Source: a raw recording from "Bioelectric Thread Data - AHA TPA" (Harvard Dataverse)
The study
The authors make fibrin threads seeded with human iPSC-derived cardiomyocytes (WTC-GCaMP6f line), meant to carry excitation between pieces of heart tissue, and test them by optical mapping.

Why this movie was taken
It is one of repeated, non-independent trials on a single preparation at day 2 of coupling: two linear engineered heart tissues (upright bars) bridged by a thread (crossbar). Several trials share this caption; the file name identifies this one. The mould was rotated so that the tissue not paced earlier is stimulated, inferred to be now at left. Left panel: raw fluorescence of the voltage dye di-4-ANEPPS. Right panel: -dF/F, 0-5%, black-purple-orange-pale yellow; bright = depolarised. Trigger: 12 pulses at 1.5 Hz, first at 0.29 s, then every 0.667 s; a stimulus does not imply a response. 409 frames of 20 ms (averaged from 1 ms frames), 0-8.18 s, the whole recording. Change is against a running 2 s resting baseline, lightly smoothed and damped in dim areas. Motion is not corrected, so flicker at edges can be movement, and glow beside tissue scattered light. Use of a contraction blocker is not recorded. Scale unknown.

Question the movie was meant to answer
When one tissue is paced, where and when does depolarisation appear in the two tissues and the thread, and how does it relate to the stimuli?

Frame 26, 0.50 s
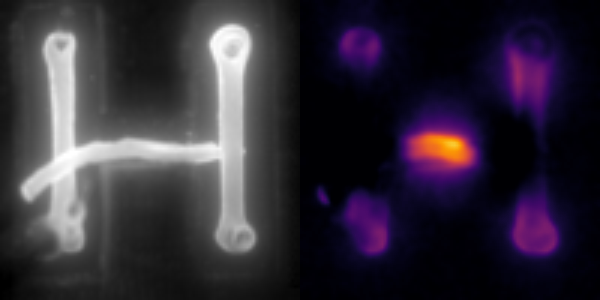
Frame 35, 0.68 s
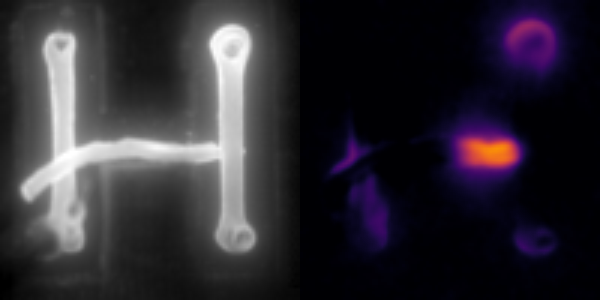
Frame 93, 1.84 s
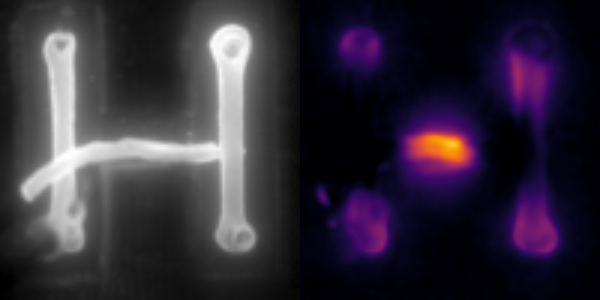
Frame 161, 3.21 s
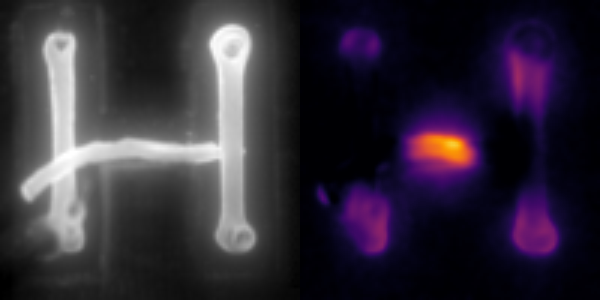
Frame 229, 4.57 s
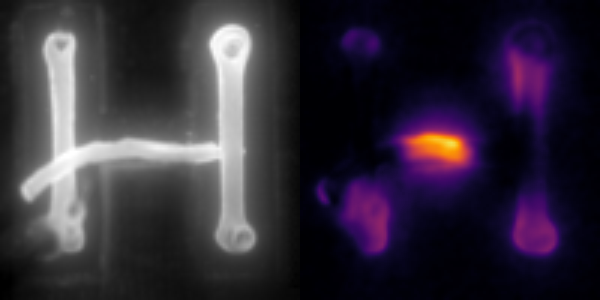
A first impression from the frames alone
The same entry delay leads to different fates: block follows about seven slowly drifting beats in the first run but only three in the second. Seen: mid-thread beats in the kymograph are about 0.66-0.68 s apart early on, and the last interval before the first miss stretches to roughly 0.70 s. After the pause of about 1.15 s, the intervals are about 0.78 s and then about 0.70 s, and the next beat fails. The wave at 7.34 s (about 0.38 s after its nearest pulse) is no later along the thread than the wave at 4.67 s at the same phase. By extrapolation it is close to the 3.97 s wave, whose successor still conducted. Inference: failure is not set by the preceding delay or recovery time alone. The thread entry seems to carry a slower memory, such as accumulating sodium-channel inactivation, ion loading or falling junctional conductance, which the pause does not fully erase. The long near-steady run that speeds up at its end, then a short classical run, could also be a system drifting across the boundary between 1:1 conduction and Wenckebach block. The notes report unequal runs but not this loss of a single delay-recovery rule. Only two blocks were recorded and sampling is 20 ms.

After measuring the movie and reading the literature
Longer rest, yet later entry into the thread
In a lab-grown heart-muscle thread paced at a fixed rate, beats a few cycles after a skipped beat entered the thread later than earlier beats that had rested no longer (4 of 4 repeat recordings of one preparation), so rest time alone does not set the entry delay; in only 1 of 6 blocks did it clearly fail to predict whether the beat crossed.

What cannot be tested comes first. Elapsed time and the pause coincide in every trial, so no measurement here separates slow decline from a memory triggered by the pause. The 1 ms frames were unavailable. Everything comes from four non-independent trials on one preparation.

Within those limits, how long the thread has rested does not by itself set how late a beat enters it. The left tissue follows every pulse from its bottom end upward; beats are lost at its junction with the thread. In the main movie the entry delay creeps from 142 to 213 ms over seven recorded beats and the eighth fails. After the pause delays are 81, 137 and 166 ms, and the next beat fails after 495 ms of recovery, which earlier allowed conduction at 185 ms.

That difference in fate is one block of six; the other five fit a simple threshold. The change in delay is the robust part. In 4 of 4 trials the third post-pause beat had more recovery than any first-run beat, yet entered 8-15 ms later than the best-recovered first-run beat. At overlapping recovery, 3 of 3 conducted post-pause beats were 25-56 ms late, and the fourth blocked. The raw fluorescence panel and three thresholds agree, so neither the running baseline nor frame averaging is a likely source. Allowing for action-potential duration shrinks the effect.

The first run was already under way when recording began, so 'seven beats' is a minimum. And because a slowly changing delay forces delay plus recovery to match the pacing period, the first run traces a moving balance point, not a free recovery curve. The reader's alternative, drift across the boundary between 1:1 conduction and Wenckebach block, therefore explains the data at least as well as fatigue.

I lean towards that drift. Strip-top latency rises in 4 of 4 trials without resetting at the block, most steeply in the two that block again, and mildly at 1 Hz. Against it, a step at the pause fits equally well, the right-hand delay hardly drifts in the first run, and the strip slows less than the junction shift requires. Thread conduction is unchanged at matched cycle length, so the change is local to strip or junction. Pacing load, light, dye, heat, sodium channels, ion loading and coupling are all untested.

The record does not mention this and no source paper was found. The nearest paper opened shows Wenckebach from a junctional step delay in rabbit AV node. What remains is a small, clean example in an engineered bridge. Trains with pauses placed early and late would decide the cause.

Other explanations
1. Post-pause memory: after the long rest the junction loses adaptation to the fast rate and is more refractory for a few beats (about 38%). For: step fit as good as drift; thread action potentials 2-6 ms longer on the second post-pause beat; right strip reaches 476 ms delay at recovery 273 ms against 489-494 ms at about 185 ms in run 1, flatter than the post-pause slope predicts, but ranges do not overlap. Against: using the previous recovery interval as the extra variable gains little (10.4 ms); does not explain the strip's steady slowing. The excess does not simply fade over run 2: in 056 it grows from 24 to 56 ms.

2. The reader's fatigue (sodium-channel inactivation, ion loading, lower junctional conductance) surviving the pause: a pacing-driven version of the drift. No channel, ion or coupling was measured.

3. Ordinary refractoriness set by diastolic interval (about 7%). DI80 at the nearest measurable site shrinks the mismatch to 8-15 ms for third post-pause beats, 25-47 ms at overlapping values. The hidden entry zone's action potential could not be measured, so this is reduced, not excluded.

4. One curve plus beat-to-beat noise (about 6%). All seven comparable conducted beats are late, in the same direction.

5. Artefact of glow, running baseline, display damping or 20 ms averaging (about 4%). Raw-panel repeat, three thresholds and far-strip reference agree; a synthetic upstroke averaged in 20 ms bins shows no phase-dependent bias at 1 ms. The pulse reference is noisier (10-15 ms fits), mainly from 056's 45 ms offset.

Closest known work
Nearest, PMC10154624 (opened, a check, passages): di-4-ANEPPS optical mapping of rabbit AV node and Purkinje junctions. Same: Wenckebach periodicity mainly from a growing step delay at a junction, with stable conduction beyond it. Left as new: the setting (human engineered tissue to thread) and the change of delay at matched recovery between successive runs, which the passages read do not report.

PMC10036810 (opened, a check, passages): AV-node model with Wenckebach 5:4 and conduction curves; mentions a model with delays set by stimulation history and cites work on facilitation. Same kind of history dependence; a model, not an engineered junction.

PMC5832261 (opened, a check, passages): simulated hysteresis and short-term memory of action potential duration. Same idea that one interval does not fix the response; differs in measuring duration, not junction delay.

PMC4935945 (opened, a check, passages): simulated Wenckebach block spreading from a heterogeneity; different mechanism.

PMC3790875 (opened, a check, passages): dye phototoxicity in crustacean neurons, with none apparent in short use. A lead only.

PMC4585316 (not opened; abstract opening): slow conduction in mixed strands of stem-cell-derived and primary cardiomyocytes.

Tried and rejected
One static delay-recovery curve: rejected (rmse 11.9 ms against 2.3-2.7 ms run-1 scatter). Diastolic interval instead of upstroke recovery: reduces, does not remove. Previous recovery interval as sole extra variable: little gain. Thread body slowing: rejected at matched cycle. Processing artefact: rejected by raw-panel repeat at three thresholds. Pre-record beats, to test whether drift began with the recording: uninformative, probably baseline edge. Right junction as independent test: suggestive, ranges do not overlap. Drift against step at the pause: not separable. General claim that recovery fails to predict block: not kept, only 1 of 6 blocks supports it.

